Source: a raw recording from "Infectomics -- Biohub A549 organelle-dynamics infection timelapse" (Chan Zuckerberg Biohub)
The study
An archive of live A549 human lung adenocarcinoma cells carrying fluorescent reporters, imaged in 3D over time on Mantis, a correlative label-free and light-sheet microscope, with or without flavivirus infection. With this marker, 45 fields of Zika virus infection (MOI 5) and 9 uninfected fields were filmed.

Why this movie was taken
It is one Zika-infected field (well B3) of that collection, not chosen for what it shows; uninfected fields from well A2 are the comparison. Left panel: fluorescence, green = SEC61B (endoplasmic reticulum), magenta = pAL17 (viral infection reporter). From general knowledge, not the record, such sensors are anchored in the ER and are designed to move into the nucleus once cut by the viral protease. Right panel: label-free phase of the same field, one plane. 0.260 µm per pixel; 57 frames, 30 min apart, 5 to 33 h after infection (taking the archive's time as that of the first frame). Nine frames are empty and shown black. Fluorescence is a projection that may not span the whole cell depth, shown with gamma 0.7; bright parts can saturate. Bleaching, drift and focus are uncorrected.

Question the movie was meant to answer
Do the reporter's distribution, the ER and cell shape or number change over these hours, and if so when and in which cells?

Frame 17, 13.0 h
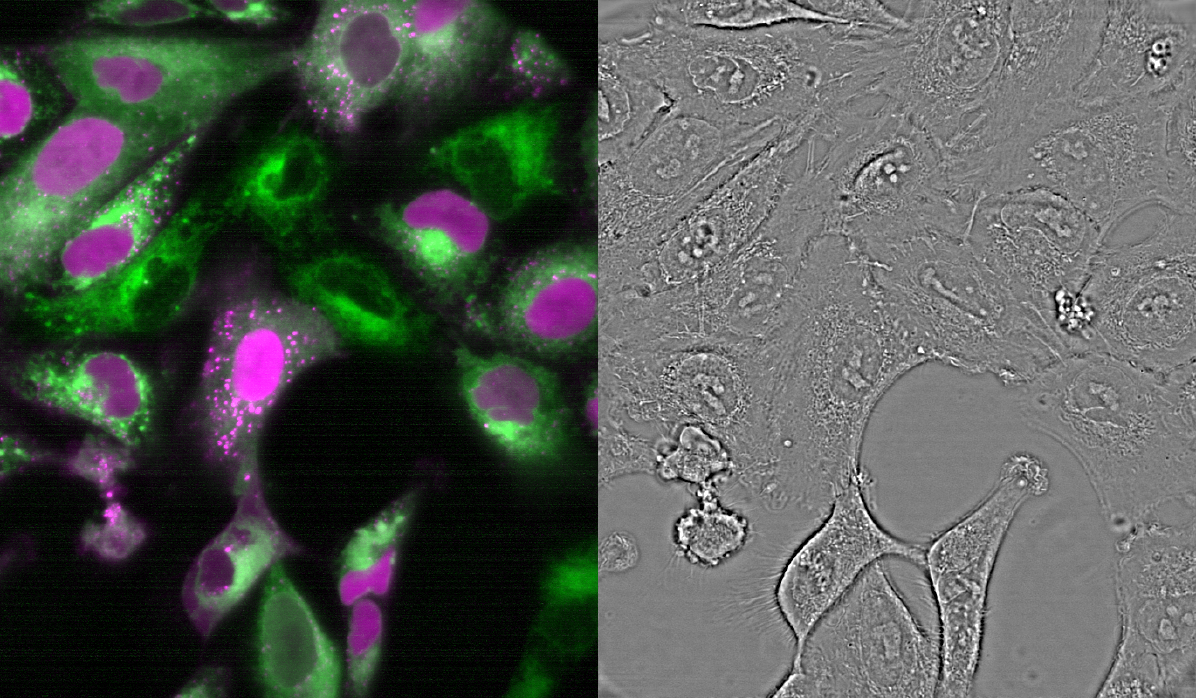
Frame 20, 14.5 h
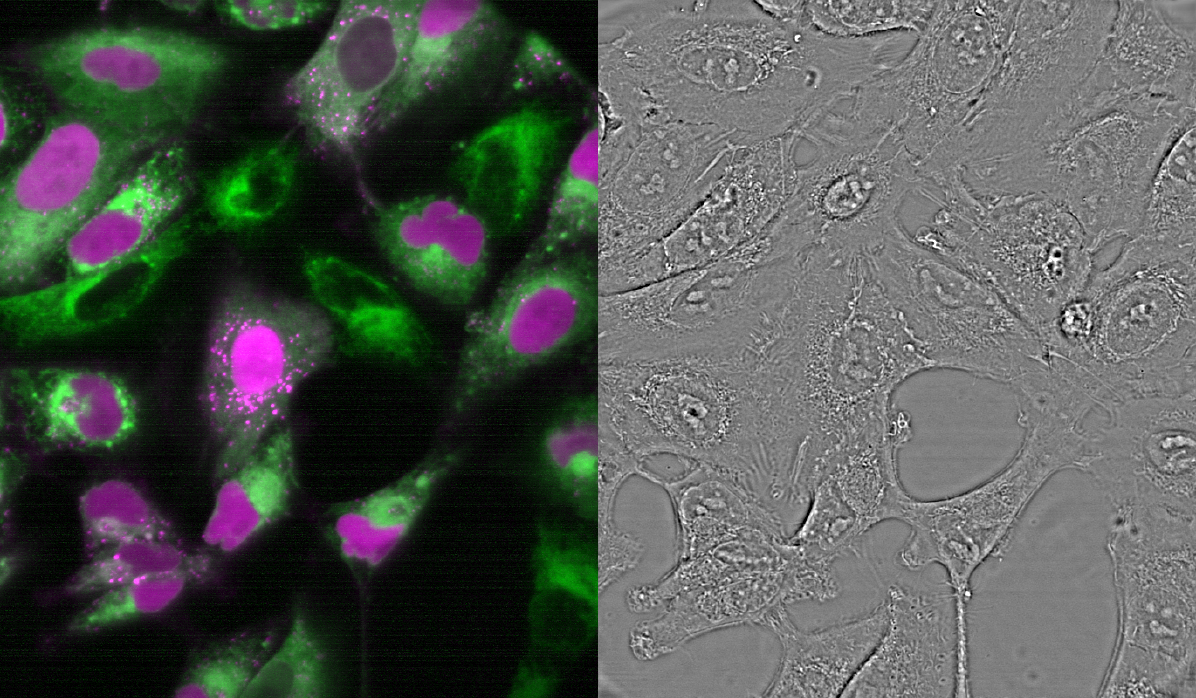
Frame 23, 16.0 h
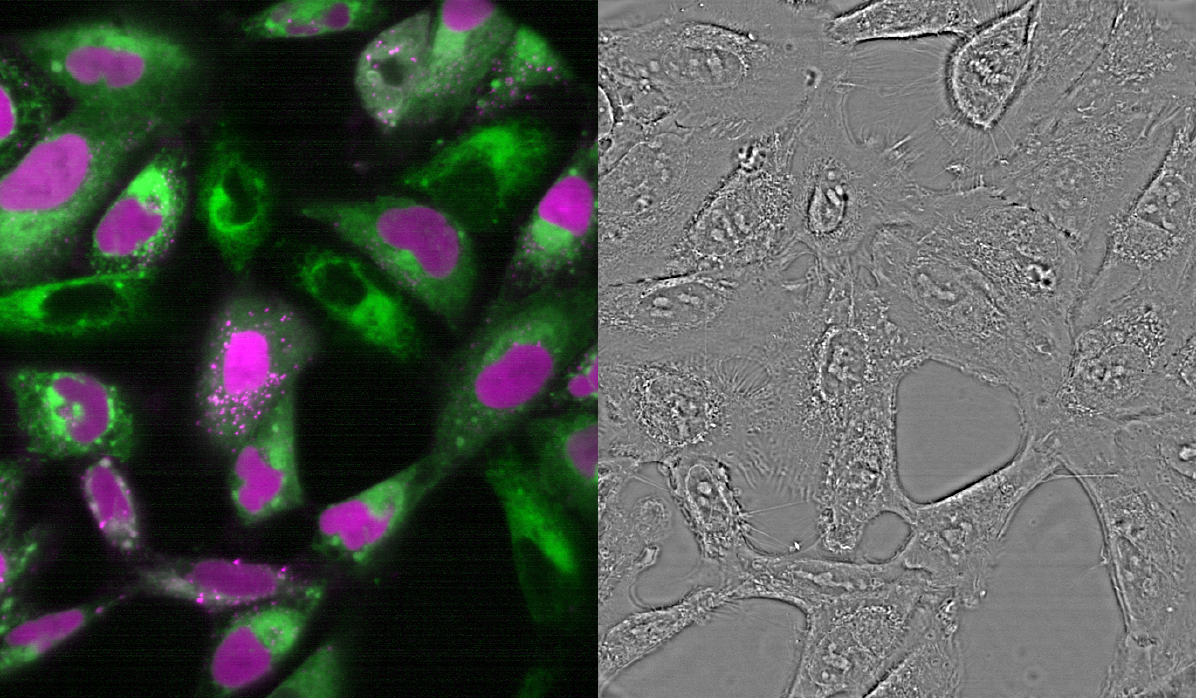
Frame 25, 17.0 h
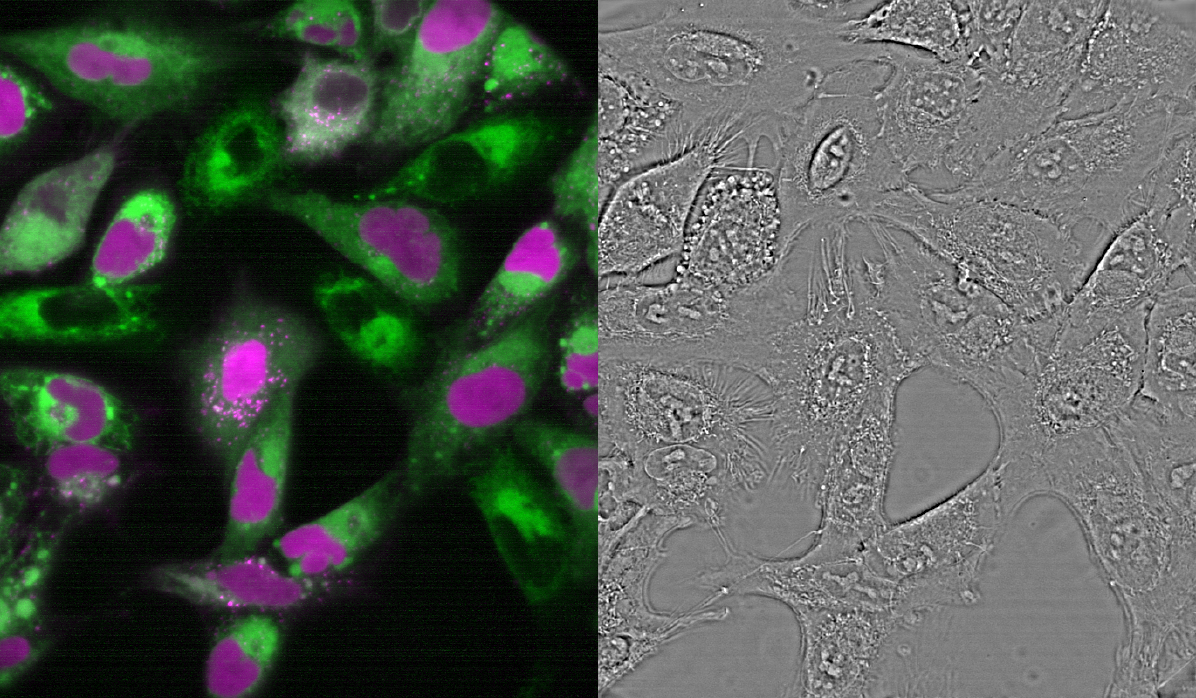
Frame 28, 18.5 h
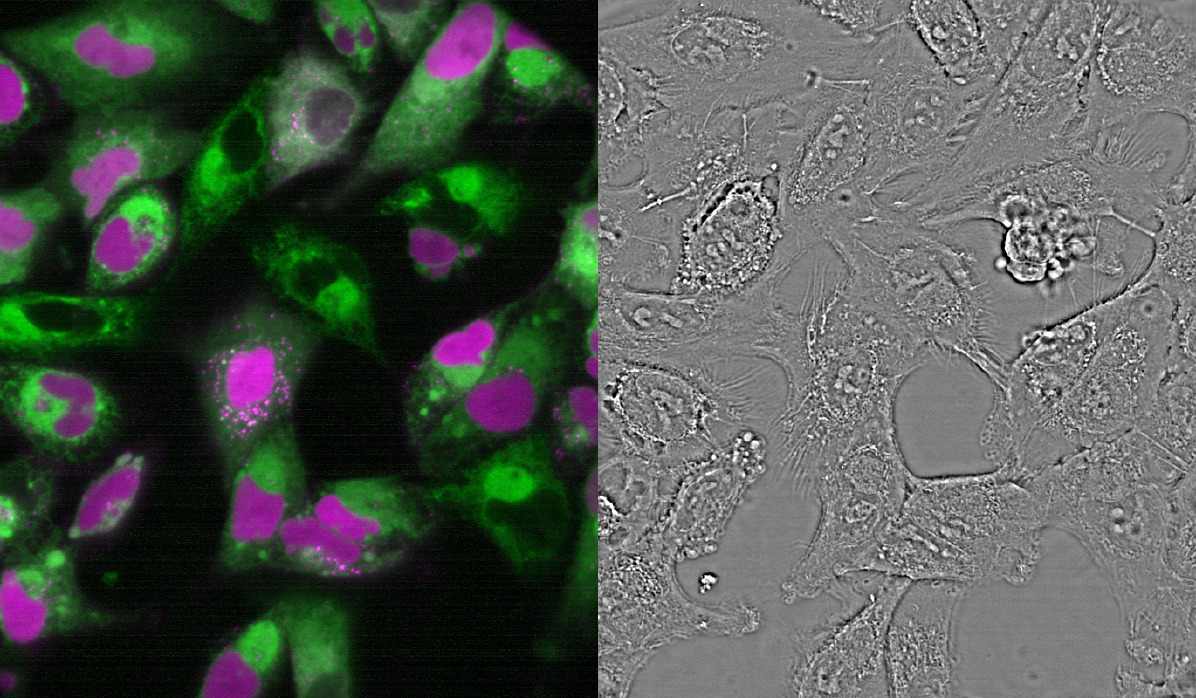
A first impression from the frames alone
The juxtanuclear ER masses come in two forms: hollow cages with a pAL17-containing core, and solid smooth spheres. The notes treat the SEC61B masses as one thing, but their structure differs. In pAL17-positive cells, SEC61B often forms a ring or shell around a core poor in SEC61B that sometimes holds pAL17 puncta (kidney-nucleus cell from about 14.5 h, left neighbour 21-23 h, lower-left cell about 24 h). In reporter-poor cells the mass is an even, sharp-edged ball beside a dark nucleus, especially 26.5-29.5 h. Other work describes perinuclear Zika replication compartments and cage-like cytoskeletal rearrangement around them. A hollow cage could be ER packed around the centrosome, Golgi or lysosomes. A solid ball could be convoluted membrane or stacked organised smooth ER. The two may be stages, different viral compartments, or an effect of SEC61B expression level combined with infection.

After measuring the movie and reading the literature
Zika ER mass: ring or solid ball
In Zika-infected lung cells the endoplasmic reticulum gathers beside the nucleus as a ring or a solid ball, two shapes already described for this virus; they are not sorted by the infection reporter, and single cells can change from one shape to the other in either direction.

The tests that would decide viral identity and true core structure, z-stacks and viral, centrosome or Golgi markers, could not be run. The proposed split by reporter, and a simple one-way maturation, both came out against the measurements.

Zika virus gathers the endoplasmic reticulum (ER) into a compact mass beside the nucleus. The first reader saw hollow cages holding reporter in reporter-positive cells and solid balls in reporter-poor, SEC61B-rich cells.

Both shapes are real. The kidney-nucleus cell and its left neighbour hold rings, and two reporter-poor cells hold smooth balls. The core dip reaches 0.58 in the kidney-nucleus cell, against 0.07-0.18 in ball cell B. Reporter puncta lie in some cores, but hollow masses in general show no enrichment (median ratio 0.90).

The sorting fails. Reporter-poor cell A is a clear ring at 19.5-22 h, and reporter-positive cells carry balls. In four infected fields 5 of 26 reporter-poor and 19 of 170 reporter-positive detections were hollow, p=0.33; these repeat the same cells.

Shape can change within a cell. Cell A fills between 21.5 and 24.5 h, and the kidney-nucleus cell between 25 and 29.5 h, while a second hole in the same mass stays sharp. But this is not a rule: of 21 ring seeds followed, 4 ended as balls, 8 stayed rings, 4 went from ball to ring, 1 was doubtful and 4 never met the ring criterion. Of 36 balls, 31 showed no ring phase. One cell in well B4 opens clearly from ball to ring. A tilted or rotated toroid, or a projection that misses part of the cell, could produce such changes; the second hole argues against defocus, not rotation.

Two of three other infected movies show both shapes; the third had 0 of 45 hollow. Frames viewed from two uninfected movies of one well show diffuse ER, even in SEC61B-rich cells, against over-expression as the sole cause.

The record reports no biology. The nearest paper, PMC8699624, describes Zika viroplasms as toroidal in 60% and spherical in 19% of infected SNB19 cells at 24 h, beside a bean-shaped nucleus, with a core that needs the centrosome. NS3 alone makes mostly spheres, and shape depends on strain (PMC13517270). ER clusters converging beside the nucleus have been filmed (PMC10754076).

So the two-form observation is a known feature of Zika infection in another cell line. What is left as possibly new is small: a few live changes of shape, two clear closings and one clear opening, whose reality needs the z-stacks.

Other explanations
1. Two different compartments sorted by reporter state: about 5%. Against: cell A is ring then ball without reporter; no association, p=0.33.
2. Shape change is optical (plane, rotation, tilt of a toroid) and not real remodelling: about 40%. For: changes go both ways, dips fluctuate between frames (A 0.41 at frame 31, 0.09 at 28), projection may not span the cell. Against: A stays solid for 13 frames; in C a second hole stays sharp while the core closes, which argues against defocus but not against rotation. Z-stacks needed.
3. Stages in a fixed order, ring to ball: about 15%. Against: 4 tracks go ball to ring, 8 stay ring, 31 of 36 balls show no ring phase.
4. SEC61B over-expression (organised smooth ER) alone: about 5%. Against: SEC61B-rich uninfected cells viewed show no ball.
5. Noise, saturation or gamma: below 5%. Green saturation at most 0.36% of panel pixels; measures linearised.

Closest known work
Nearest: PMC8699624 (opened). Same: Zika perinuclear ER viroplasm, toroidal 60% and spherical 19% at 24 h, bean-like nucleus, centrosome and Golgi at core. Differs: SNB19 cells, shape frequencies from fixed cells; no change of shape followed in the passages read. Left as new: A549, and a few live changes of shape.
PMC13517270 (opened): Zika compartments toroidal 96%, NS3-only ones 76% spherical; strain dependent.
PMC10754076 (opened): live ER clusters grow, merge and converge beside the nucleus in HeLa; no core change in the passages read.
PMC7708840 (opened): Sec61beta-GFP crescent of dense ER with dsRNA in Zika-infected U87, fixed 48 h.
PMC9640912 (opened): ER-anchored protease sensor moves to nucleus with ER increase in dengue; not about shape.
PMC8435300 (abstract only): Zika factories of deranged ER by tomography.

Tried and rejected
One-way filling of rings, my earlier reading: tested by tracking 21 ring seeds and 36 balls; the result went against it as a rule. Area-closing depth failed, giving 0 for visible cores open to the nucleus, and was replaced by the directional dip. The hand-seeded dip underrates C at frames 26-33 (-0.02 to 0.13) where the point sits off the core; automatic tracking gives mostly 0.3-0.5 there. A B4 cell that fills by eye at frames 44-48 keeps a dip of 0.16-0.46 afterwards in track 17, possibly from nuclear lobes, so it is not counted. Some tracks jump to other structures (4, 11, 16 late). Cell I starts with only a faint core (0.15-0.24), so its fall to 0.03-0.09 is weak evidence. Phase crops were uninformative. The lower-left ring at frame 39 was seen but not tracked. Z-stacks, viral, centrosome and Golgi markers: needed, not available.

